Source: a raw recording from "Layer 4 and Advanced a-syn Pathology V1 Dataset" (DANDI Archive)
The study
Alpha-synuclein preformed fibrils, which seed Lewy-like aggregates, were injected into mouse primary visual cortex (V1), and neuronal calcium was imaged there in vivo months later. The file does not say whether this mouse (Thy1-jRGECO1a, number 1258) received fibrils or was a control.

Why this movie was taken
It is one of many recordings made to follow V1 activity, here a spontaneous run 11 months after injection; other runs used visual stimulation. Two-photon imaging of jRGECO1a, a red calcium indicator in excitatory neurons that brightens when they fire and does not label aggregates. Left: fluorescence, fixed contrast. Right: same field, rise above each pixel's 30th percentile in this clip (dF/F), black 0% to white +51%; fine speckle is noise, embossed edges are tissue motion. Excerpt of raw frames 353-952 of 3000 (10 Hz), 4 averaged per frame: 150 frames, 0.4 s apart, 0 to 59.6 s of clip time. Frames were rigidly aligned (largest shift 7 px) and smoothed in space and time, so brief events are blurred; bleaching was not corrected. Scale not recorded; orientation may be rotated or mirrored. The clip was not chosen for its content and may be uneventful.

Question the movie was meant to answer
Which cells, if any, change in fluorescence during a spontaneous run, when, and are any changes isolated or shared across the field?

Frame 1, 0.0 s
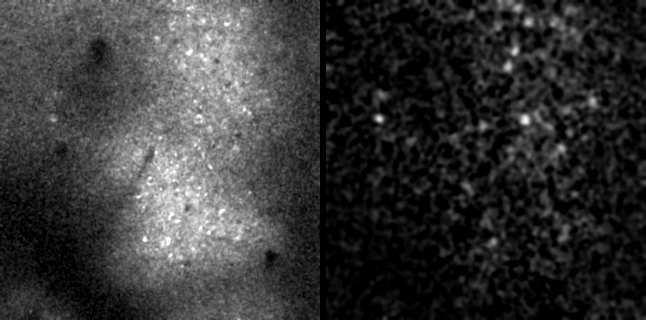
The field is a patch of mouse primary visual cortex in which excitatory neurons carry jRGECO1a, a calcium sensor. When such a neuron fires, voltage-gated channels admit calcium, the sensor's calmodulin binds it and fluorescence climbs; as pumps and exchangers clear the calcium, the signal falls. In Thy1-jRGECO1a lines the mean half-decay after a visual response is only 0.11–0.18 s (PMC6181368), so a rise lasting a second or more probably means continued firing, although the smoothing here stretches brief events. Cell bodies appear as small spots and rings, the rings fitting a sensor with a nuclear export signal, set in a haze of dendrites and axons. Some small bright specks may be lysosomes, where this sensor accumulates. Blood vessels lack the sensor and probably make the dark streak and round gaps; the broad dim areas may lie under surface vessels or be poorly labelled.

With no visual stimulus being tested, firing should reflect recurrent cortical drive and behavioural state. Synuclein pathology could alter that balance, but this animal's treatment is unknown and aggregates are not labelled.

At this moment activity looks sparse: one soma-sized site near the centre and another isolated on the dimmer side stand clearly above their own baselines, with a looser group of weaker sites along the upper labelled band. The haze is also slightly raised, by about 8% in that band and 4–5% overall, so weak shared input may be present, but there is no strong field-wide event. Whether the raised cells are starting or ending transients cannot be told yet.

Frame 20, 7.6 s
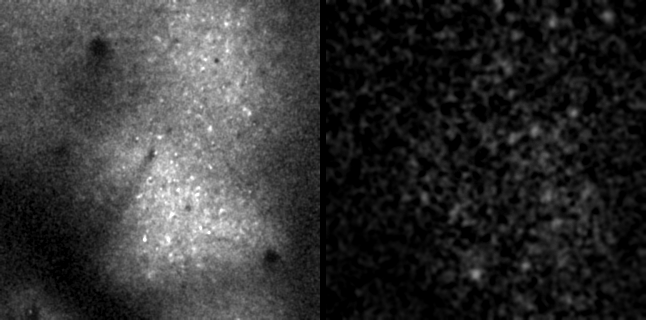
The excitatory neurons are firing in brief, largely separate bouts, with different cells taking turns. The two cells raised at the start are back near baseline by 1.2 s, so they had stopped firing. By then a ring-shaped soma beside the vessel streak has lit up strongly; it halves by 1.6 s and climbs again at 2.4 s, probably a second bout, as another cell on the dimmer side rises. Both are down by 4.0 s, a near-silent moment. One cell in the upper band is rising by 4.4 s and a second joins it at 5.2 s. The second has mostly faded by 6.4 s while the first stays high until 6.8 s and has lost more than half its rise by 7.6 s, probably because it kept firing longer.

Two adjacent somata on the flank of that band are raised at different times, one at 0.4–2.4 s and again near 4.8 s, the other at 5.6–7.6 s, so being neighbours does not make them co-active. The haze of dendrites and axons does lift by 5–6% across the field at 0–1 s and at 5.2–5.6 s, so weak shared input runs beneath this sparse firing, and weak or single spikes could be missed. Only a faint site near the lower labelled edge stands out among the cells now.

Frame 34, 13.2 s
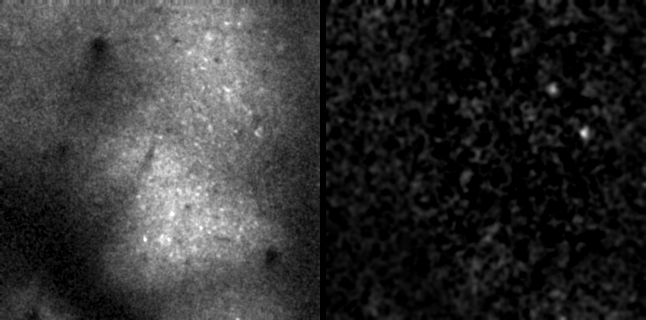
The excitatory neurons still fire mostly in turns, and a faint shared rise of about 6% again accompanies part of the interval, now lasting longer. At 8.4 s a few scattered somata brighten, one in the upper band and others in the lower labelled area, while the haze of dendrites and axons between them lifts weakly. By 9.6 s a ring-shaped soma between the two labelled areas has risen most strongly. It stays high at 10.4 s and is near baseline by 11.2 s, when the haze has also subsided. The haze may reflect a modest rise in network input, though a small focal shift could mimic it.

Near-quiet at 11.2 s gives way to different cells. By 12.4 s one soma high in the upper band and another on its flank are raised; the first is gone by 13.2 s, while the flank cell remains bright and a weaker neighbour strengthens. Cell detail looks softer by then, so axial motion may contribute to these last changes.

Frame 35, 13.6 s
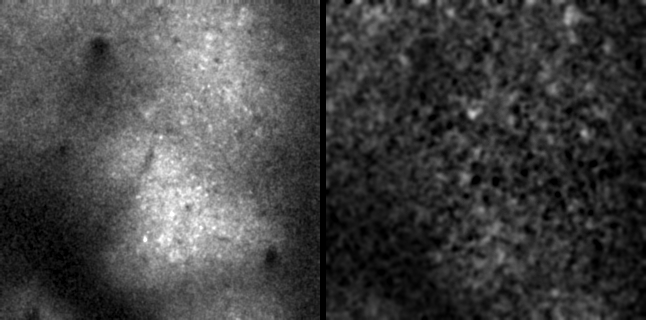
The tissue probably moved along the imaging axis here, so this is the first strong field-wide rise but not clear evidence of a shared burst of firing. Cell detail had already softened at 13.2 s, before the haze of dendrites and axons grew. Within 0.4 s the haze lifts to about 10% above baseline over the whole field, as much in the poorly labelled lower corner, where the dF/F view damps it, and most on the dimmer side. Meanwhile many soma-sized spots, especially in the middle, stay dark against it, and several bright cells in the upper band blur or fade. A change of plane would do this, taking some cell bodies out of focus and bringing others in. Synchronous firing of most cells should have brightened the somata along with the haze.

The two flank cells drop together, perhaps more from lost focus than from calcium clearance, while one site between the labelled areas and another high in the upper band stand out. These may be firing neurons or structures newly in focus. If the mouse moved, arousal could also have raised network input, so a real neuropil contribution remains possible.

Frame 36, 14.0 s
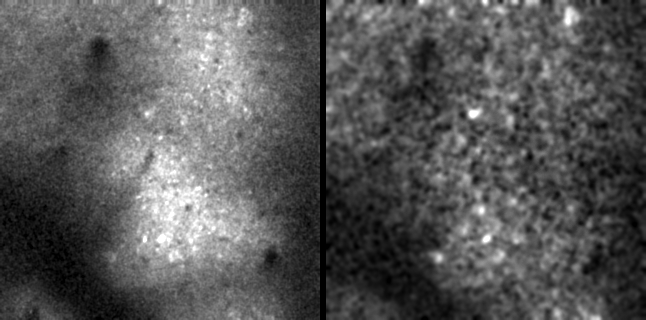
The excitatory network now looks more active, with a shared rise in the haze of dendrites and axons and strong calcium rises in a few cell bodies. The haze climbs to about 19% above baseline across the field, while many of the dark soma-sized spots fill in. The site between the labelled areas and the one high in the upper band both strengthen, and at least two compact sites in the lower labelled area and one on its dim flank join them. A weaker site on the far flank fades, so cells do not all follow the haze.

The tissue is steadier and details are crisper than at 13.6 s, but it has not returned to its usual plane: the pattern of cell bodies still differs from the one before the movement. Part of the haze and some of the new bright sites could therefore belong to a different depth. Against focus alone, GFP-labelled V1 cells, which cannot report calcium, change by only about 1% on average at running onset (PMC12119086), far less than this rise. Probably a wave of common input, perhaps linked to arousal or movement, recruits a minority of neurons while the plane is displaced.

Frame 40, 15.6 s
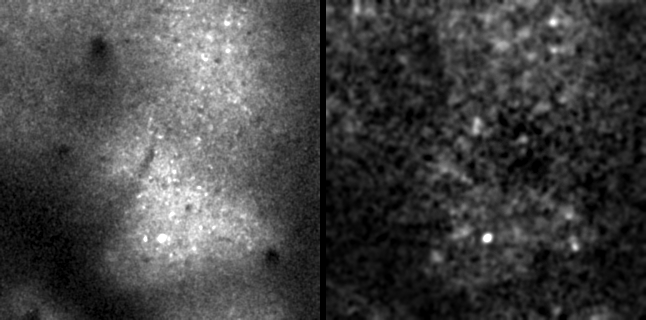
The shared rise is ending, and one excitatory neuron in the lower labelled area has become the clearest case of real firing. Its soma is strong by 14.4 s and stays bright at 15.6 s, through both the soft and the sharper views, so focus alone is unlikely to explain it. It probably kept firing after its neighbours slowed: the site on the dim flank fades from 14.8 s and has lost about half its rise by 15.6 s.

The haze of dendrites and axons declines only slightly until 15.2 s, when it is still about 16% above baseline, then drops to about 11% by 15.6 s, lowest between the labelled areas and highest in the upper band. Cell detail has come back by then, so haze persists in the usual plane, which favours a real calcium rise in dendrites and axons and leaves focus as only part of the story. The site high in the upper band fades by 15.2 s and the one between the labelled areas is lost between 14.8 and 15.6 s; both may have been structures briefly brought into focus. New weak sites in the upper band and on the far lower flank may be firing or refocusing.

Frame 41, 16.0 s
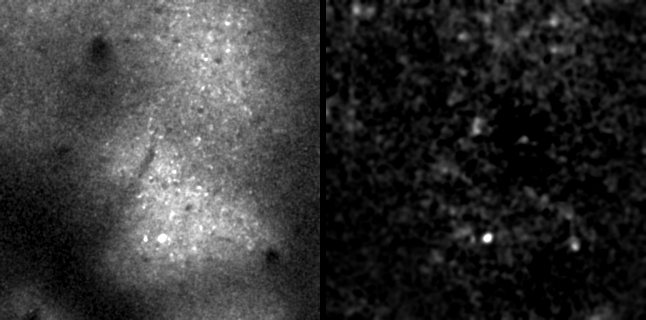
The shared rise is over, and the haze of dendrites and axons has dropped within 0.4 s from about 11% to about 3% above its usual level. It is already below baseline in a broad patch between the two labelled areas, where even the noise has sunk, and near the lower edge, while the upper band remains slightly raised. Baseline here is only the 30th percentile of the clip, so calcium clearance after the wave can carry quiet tissue below it without any absolute floor being crossed. Reduced synaptic input, residual tissue displacement, or blood vessels dilating after the activity and absorbing more light could each deepen the local dip; this clip cannot separate them.

Against that falling background, the bright soma in the lower labelled area stays strongly raised, further support for sustained firing in one neuron. A ring-shaped soma within the dark patch and a site on the far lower flank also remain weakly raised, as does an elongated site above the vessel streak. Most weak sites in the upper band fade with the haze, so much of their earlier brightness was probably shared background rather than their own firing.

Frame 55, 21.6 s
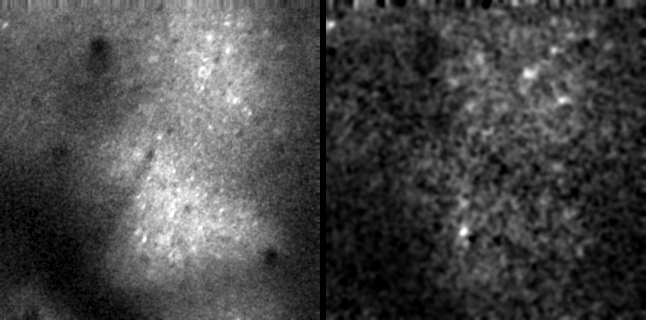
The excitatory network went through a quiet spell of several seconds with single cells taking turns, and is now in a second field-wide rise that again comes with tissue movement. The long-firing soma in the lower labelled area has lost much of its rise by 16.8 s and is nearly clear by 17.6 s. A near neighbour is strongly raised by 18.0 s, weaker at 18.8 s and close to baseline by 19.6 s, so it probably fired separately.

The haze of dendrites and axons stays at or up to 2% below baseline until 19.6 s, lowest between the labelled areas, while cell detail is sharp. Low network input could explain this, with vessel dilation still possible.

By 20.8 s cell detail is already softening while the haze has lifted only about 3%, and at 21.6 s the haze is up about 12% across the field as somata blur or vanish and others appear. Movement may both shift the plane and accompany arousal, and as in the first wave it slightly precedes the main rise. The soma on the upper band's flank was raised from 20.0 s, before detail softened, favouring some real firing, whereas the bright lower site beside a dark spot is probably a displaced cell.

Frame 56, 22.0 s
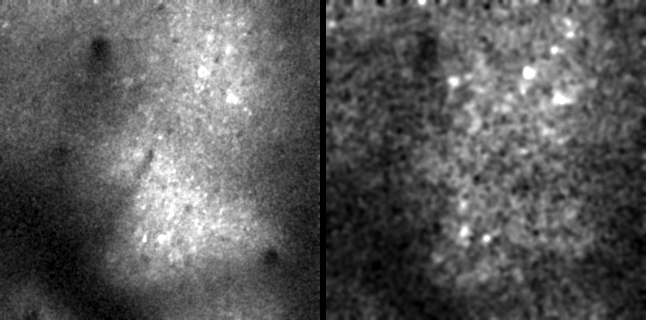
The excitatory network's second shared rise is strengthening, and several cell bodies in the upper labelled band now stand out, unlike the first wave, when the bright sites lay mainly in the lower area and between the areas. Within 0.4 s the haze of dendrites and axons lifts from about 12% to 21% above baseline, and to 27% in the upper band. Two somata already raised, one within the band and one on its flank, brighten well beyond that haze. Two compact sites higher in the band are also up, and an isolated one beside it appears anew. Growth at the same locations could be real calcium entry, probably from common input recruiting a minority of cells.

Focus complicates this, because the view is now as far from the usual plane as at any time so far: the soma within the band was a ring and now looks more filled, which could mean a plane cutting its edge instead of its nucleus, and dark soma-sized spots persist in the middle. In the lower area, the bright site's dark partner disappears, supporting displacement there, while the compact soma that fired through the end of the first wave brightens again beside them.

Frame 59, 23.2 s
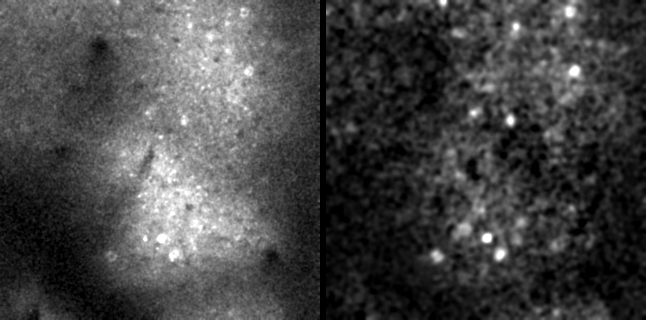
The second shared rise is waning, leaving a handful of separate excitatory neurons bright, much as after the first wave. The haze of dendrites and axons peaks near 23% above baseline at 22.4 s, weakens at 22.8 s and has halved to about 11% by 23.2 s, lowest between the labelled areas and on the dimmer side and still 17% in the upper band.

In the lower labelled area, the compact soma stays bright as the haze falls. A ring-shaped soma on the area's edge, at the place of the dim-flank site of the first wave, joins at 22.4 s and a near neighbour brightens strongly by 22.8 s. Their persistence as the view sharpens favours real firing, probably outlasting the common input, although refocusing may have helped reveal them.

In the upper band, one of the two strongest somata vanishes by 22.8 s and the other spreads into a fading glow, while a ring-shaped soma nearby rises. A change of plane would produce that exchange, but with a sensor this fast the end of firing could too. The ring and a compact site between the areas, which strengthens to 23.2 s, could be firing or refocused.

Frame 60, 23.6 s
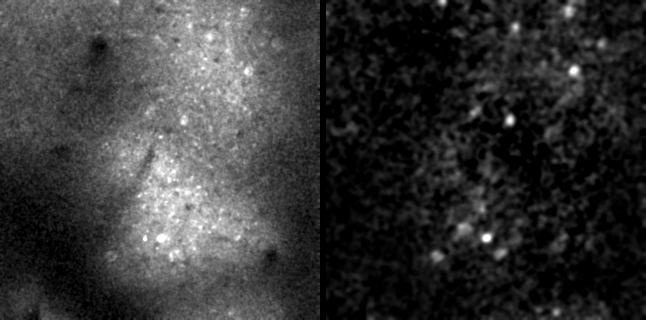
The second shared rise is giving way toward the kind of low state that followed the first, with a few excitatory neurons still holding raised calcium. Within 0.4 s the haze of dendrites and axons falls from about 11% to 4% above baseline, and is close to baseline between the labelled areas and on the dimmer side while the upper band remains about 8% up. Its rapid fall after both waves suggests a repeatable aftermath, such as reduced synaptic input, vessel dilation or tissue settling, which this clip cannot separate.

Three sites barely dim as the haze falls: the compact soma in the lower area, the ring-shaped soma in the upper band and the compact site between the areas. The view is sharp, and a cell merely back in its usual plane should sit near its own baseline, so the last two now look more like real firing than refocusing. The near neighbour in the lower area fades sharply and the edge soma more modestly, probably because their firing slowed and calcium is clearing, though falling background contributes.

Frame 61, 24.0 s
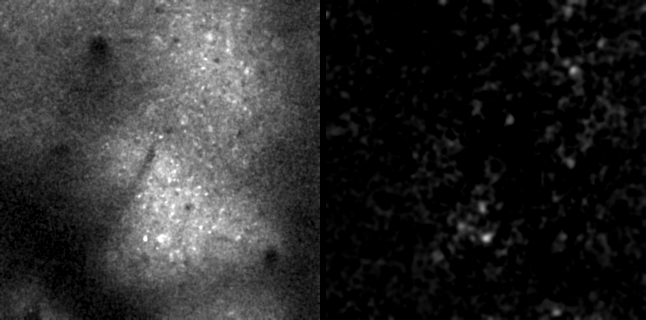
The excitatory network sinks into its low state, and the last bright neurons now lose much of their raised signal together. The compact site between the labelled areas falls most steeply, by about two thirds. The ring-shaped soma in the upper band and the compact soma in the lower area lose roughly half their rise but stay the clearest cells, while the edge soma and its neighbour nearly merge with the background.

Firing has probably stopped or slowed in these cells and calcium is being cleared. Yet such distant cells dropping within 0.4 s, alongside the haze of dendrites and axons, also points to a shared influence, either falling network input or a non-calcium loss of light from vessel dilation or slight displacement. The haze itself fell by only about 6%, far less than the cells did, so a general loss of light cannot account for most of their decline. It is now below baseline across most of the field, though only slightly. A weak site on the upper band's far flank barely exceeds noise.

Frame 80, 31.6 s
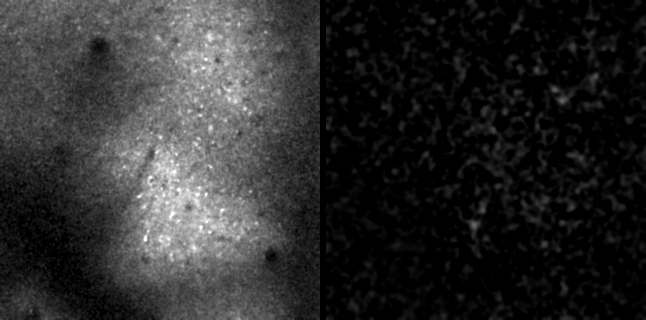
The excitatory network has returned to sparse, turn-taking firing after the second wave and is now nearly silent. The compact soma between the labelled areas is at baseline by 24.4 s, then bright again at 26.4 s as a ring in a sharp view with no haze rise, before clearing by 27.6 s. A renewed rise in one cell against a flat background is good evidence of firing. A soma on the far lower flank stays raised through 25.2–26.4 s, and another cell in the lower area rises strongly at 26.8–27.6 s, as the first fades, and declines through 28.8 s.

By 29.2 s a different soma between the areas gives the strongest rise, while two adjacent sites in the upper band rise more modestly. It is bright until 30.0 s, has dimmed clearly by 30.4 s and is almost gone by 31.6 s, when only a trace of the pair remains, as expected once firing stops and calcium is cleared. The haze was deepest, about 4% below baseline, at 24.4 s and was back at baseline by 25.6 s, later between the labelled areas, so the low state after the wave lasted under two seconds. These isolated rises show that single cells fire without a shared wave.

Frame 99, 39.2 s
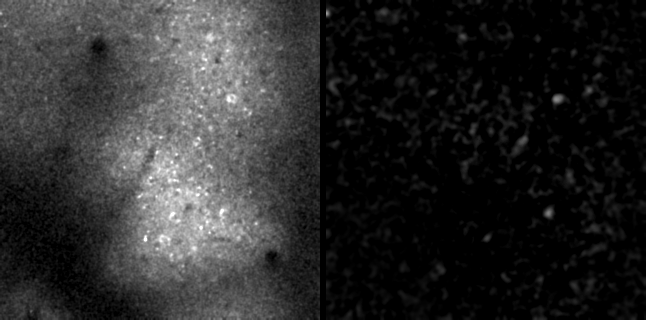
The excitatory network has gone through another shared rise, much weaker and slower than the two strong ones, and has again dropped slightly below baseline with a few cells still bright. The haze of dendrites and axons lifts faintly from 32.0 s and more in the upper field by 35.2 s. It peaks near 6% at 36.0 s and still spans the field at 36.8 s, having reached the lower labelled area, then weakens at 38.0 s. Cell detail does not soften as it rises, so focus is a poor explanation and common input, building gradually, a better one. A few cells rise in turn: the lower-area neuron of 27 s at 32.0 and again at 34.0 s, two in the upper band at 35.2 s, and several scattered sites at 36.8 s. The somata that shone most in the lower area during the strong waves stay silent.

By 39.2 s the haze is about 1.5% below baseline, a shallower dip than after the strong waves. The brightest upper-band spot persists through 38.0 s, but the ring-shaped soma now raised is slightly offset from it. They could be one neuron cut at different depths or two neighbours, so continuous firing is unproven. A compact soma in the lower area is newly raised, against the falling background.

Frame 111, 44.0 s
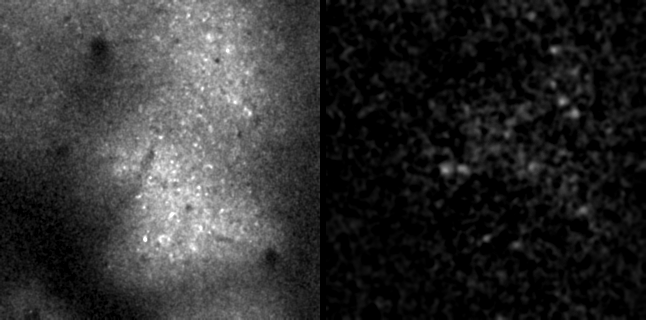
The excitatory network has come out of its low state into sparse firing, with no strong wave. The ring-shaped soma in the upper band and the compact lower soma outlast the weak rise: at 40.0 s both are still raised, with brief company on the band's far flank and the lower flank, and by 40.8 s the ring is gone and the lower soma has halved. The lower soma then rises again at 41.6–42.4 s, a second bout, and is near baseline by 43.2 s.

One soma on the upper band's flank behaves similarly. It is raised from 40.0 s, dips at 42.4 s, is strongest at 43.2 s and is falling by 44.0 s, suggesting repeated bouts of firing, although the dip could include movement. A site above the vessel streak, between the labelled areas, also peaks at 43.2 s and has nearly cleared by 44.0 s. Two neighbours beside the streak are both raised by then, one having led the other by about 0.4 s.

The haze lifts weakly and broadly at 42.4 s, then persists mainly between the labelled areas, perhaps from local synaptic input. A raised spot near the former ring is again slightly offset, so its identity remains open.

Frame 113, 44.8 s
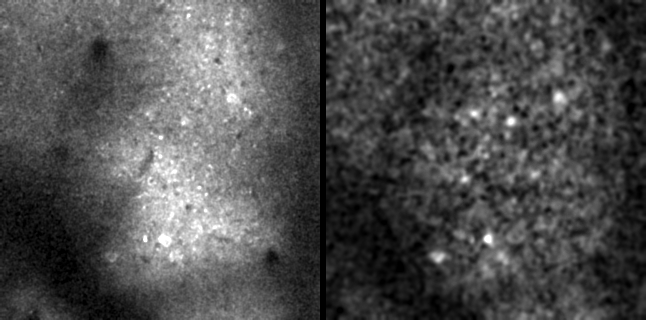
The excitatory network has entered another strong shared rise, so the sparse firing at 44.0 s was only a short interlude before it. The haze of dendrites and axons is up about 8% at 44.4 s and 15% across the whole field by 44.8 s, while cell detail softens, less than in the first two waves, and dark soma-sized spots appear in the middle. As before, common input, perhaps tied to arousal, and movement along the imaging axis probably overlap.

Two cells make the stronger case for firing. A compact soma in the lower area and a site between the labelled areas, both at places that were bright in the second wave, brighten stepwise at fixed positions from weak rises at 44.0 s. Yet the soma also changes from a ring to a filled spot, so a new plane through it could add to its signal.

In the upper band, the flank soma that fired at 43.2 s sinks into the haze, while the ring-shaped soma last raised at 39–40 s brightens two to three cell widths away. These are separate neurons, so this is a handover between cells or an effect of refocusing, not a recovery of the first. The pair beside the vessel streak also merges into the haze. A ring-shaped soma on the lower area's edge, on the dimmer side, is newly bright where one stood in both earlier strong waves; it remains ambiguous.

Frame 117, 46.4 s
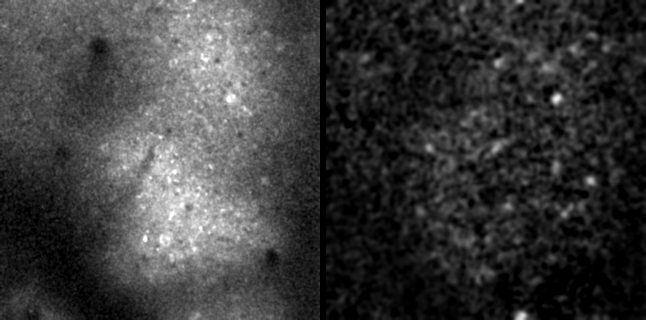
The fourth shared rise is ending, while the ring-shaped soma in the upper band gives its strongest rise. It climbs steeply through 45.2 s, is highest at 45.2–46.0 s as the haze of dendrites and axons subsides, and is falling by 46.4 s. Rising and holding against a fading background favours real firing. This is the neuron raised at 39–40 s, not the flank soma that fired at 43.2 s, which stays within the haze.

The compact lower soma and the ring on the lower area's dim edge hold through 45.2 s, then fade together over about a second, slower than this fast sensor needs, so their firing probably tapered off. The lower soma also returns from filled spot to ring, so focus may contribute. The brightest site between the labelled areas is still clearly raised at 45.2 s and is lost by 46.0 s, in step with these cells.

Two other cells, on the far flank and at the field's lower edge, outlast the others. The haze peaks near 16% above baseline at 45.2 s and is down to about 7% by 46.4 s, still raised in the lower labelled area and below baseline only in a small patch toward the far lower corner. Faint elongated streaks could be dendrites or displaced vessel edges.

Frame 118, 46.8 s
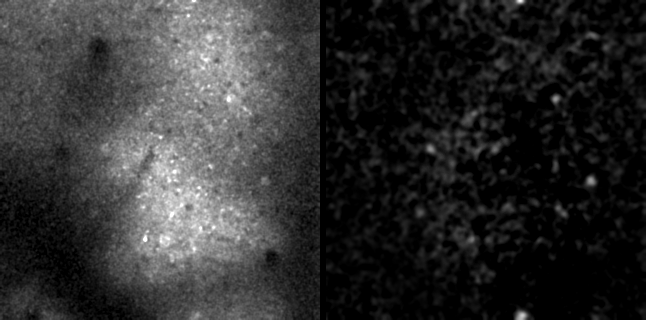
The excitatory network's shared rise collapses to about baseline within 0.4 s, while calcium falls quickly in one neuron and holds in others. The haze of dendrites and axons drops by about 6% and is now below baseline in roughly a third of the field, chiefly between the labelled areas and toward the far lower flank, and least around the vessel streak. A fast fall after each strong rise strengthens a link to the preceding wave, but reduced synaptic input, vessel dilation and tissue settling remain possible causes.

The ring-shaped soma in the upper band loses nearly half its rise, more than its surroundings do, so it has probably stopped firing and is clearing calcium. The far-flank soma and the one at the lower edge dim little beyond the fall of their surroundings, as does a weaker site on the far side of the vessel streak. A uniform loss of light should have lowered them too, so their calcium is probably still being sustained at this moment. Weak upper-band sites fade with the haze, suggesting that much of their signal was shared background.

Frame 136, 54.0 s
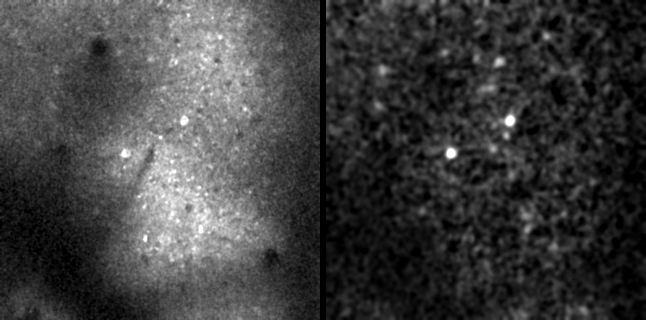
The excitatory network climbs out of its low state into isolated firing, and now two cells give very strong calcium rises over a modest shared rise. The haze of dendrites and axons is lowest, about 4% below baseline, at 47.2–47.6 s, recovers first in the lower half, and is back at baseline by 49.6 s. The far-flank and lower-edge somata are both at baseline by 47.6 s, so their sustained calcium lasted only about another second; the lower-edge soma rises again at 49.2–50.4 s, by more than the haze changed, and probably fired a second time.

A cell at the lower area's edge rises twice, near 50.0 s and near 51.6 s. An upper-band soma peaks at 52.8–53.2 s and is still about half raised. The soma beside the vessel streak was weakly raised from 51.6 s, whereas the one between the labelled areas appears from background within about half a second, at the same place as the cell that fired alone at 26.4 s and joined the rise at 44.8 s. Both are probably firing vigorously, though cell detail is slightly softer. The haze has crept up since 50 s and now stands about 8% above baseline across the field, so their overlap, with weaker upper-band sites, may reflect modest common input or chance.

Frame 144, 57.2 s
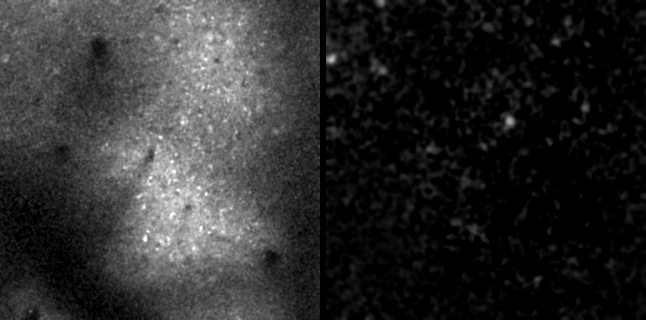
The excitatory network's modest shared rise lasts until about 56.4 s and has now collapsed to just below baseline. The two strong cells hold their calcium through 54.8 s, then part ways. The soma beside the vessel streak is down to about half by 55.2 s and gone by 55.6 s, while the one between the labelled areas stays bright, so their overlap did not reflect lasting joint firing.

The haze of dendrites and axons stays 6–9% above baseline across the field, with a local brightening around the streak at 55.2–56.0 s. A spot near the lost soma brightens, about a cell's width or more away and where one of the streak pair shone at 44.0 s, probably a neighbour firing. The between-areas soma dims at 55.6–56.0 s, rebounds at 56.4–56.8 s and is fading now; this could be a second bout of firing or a passing focal dip. At the outermost edge of the dimmer side, one cell is bright at 54.8–56.4 s and another close by at 56.4–57.2 s.

Within about 0.8 s the haze has fallen some 6–8% and is slightly below baseline, more so in the lower half, so even a weak rise can end in a rapid drop, its cause still unresolved.

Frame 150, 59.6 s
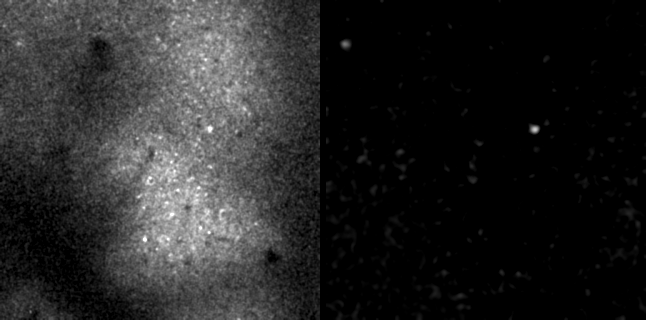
The excitatory network sinks into its emptiest low state yet, and two widely separated neurons then start firing within it. The previously bright soma between the labelled areas has cleared its calcium by 57.6 s. From 58.0 to 58.8 s all the haze of dendrites and axons lies below baseline, by about 9–10%, deeper than the 2–4% dips after the strong waves. Low synaptic input or vessel dilation could explain this, but the fall is nearly uniform and reaches dim tissue too, so a change in excitation or collected light is also possible. Bleaching is not a likely cause: the drop took under a second and quiet levels had barely drifted before it.

A different compact soma between the areas, clearly apart from the last one but at the place of the cell that fired at 29–30 s, is barely above baseline at 58.0–58.8 s, then climbs steeply to 59.6 s. A cell near the edge of the dimmer side rises alongside it. Both grow at fixed positions with little change in the haze, strong evidence of firing; their overlap may be chance or sparse common input. Noise is higher at the clip's end, so the faint speckle in the dim lower flank does not establish haze recovery.

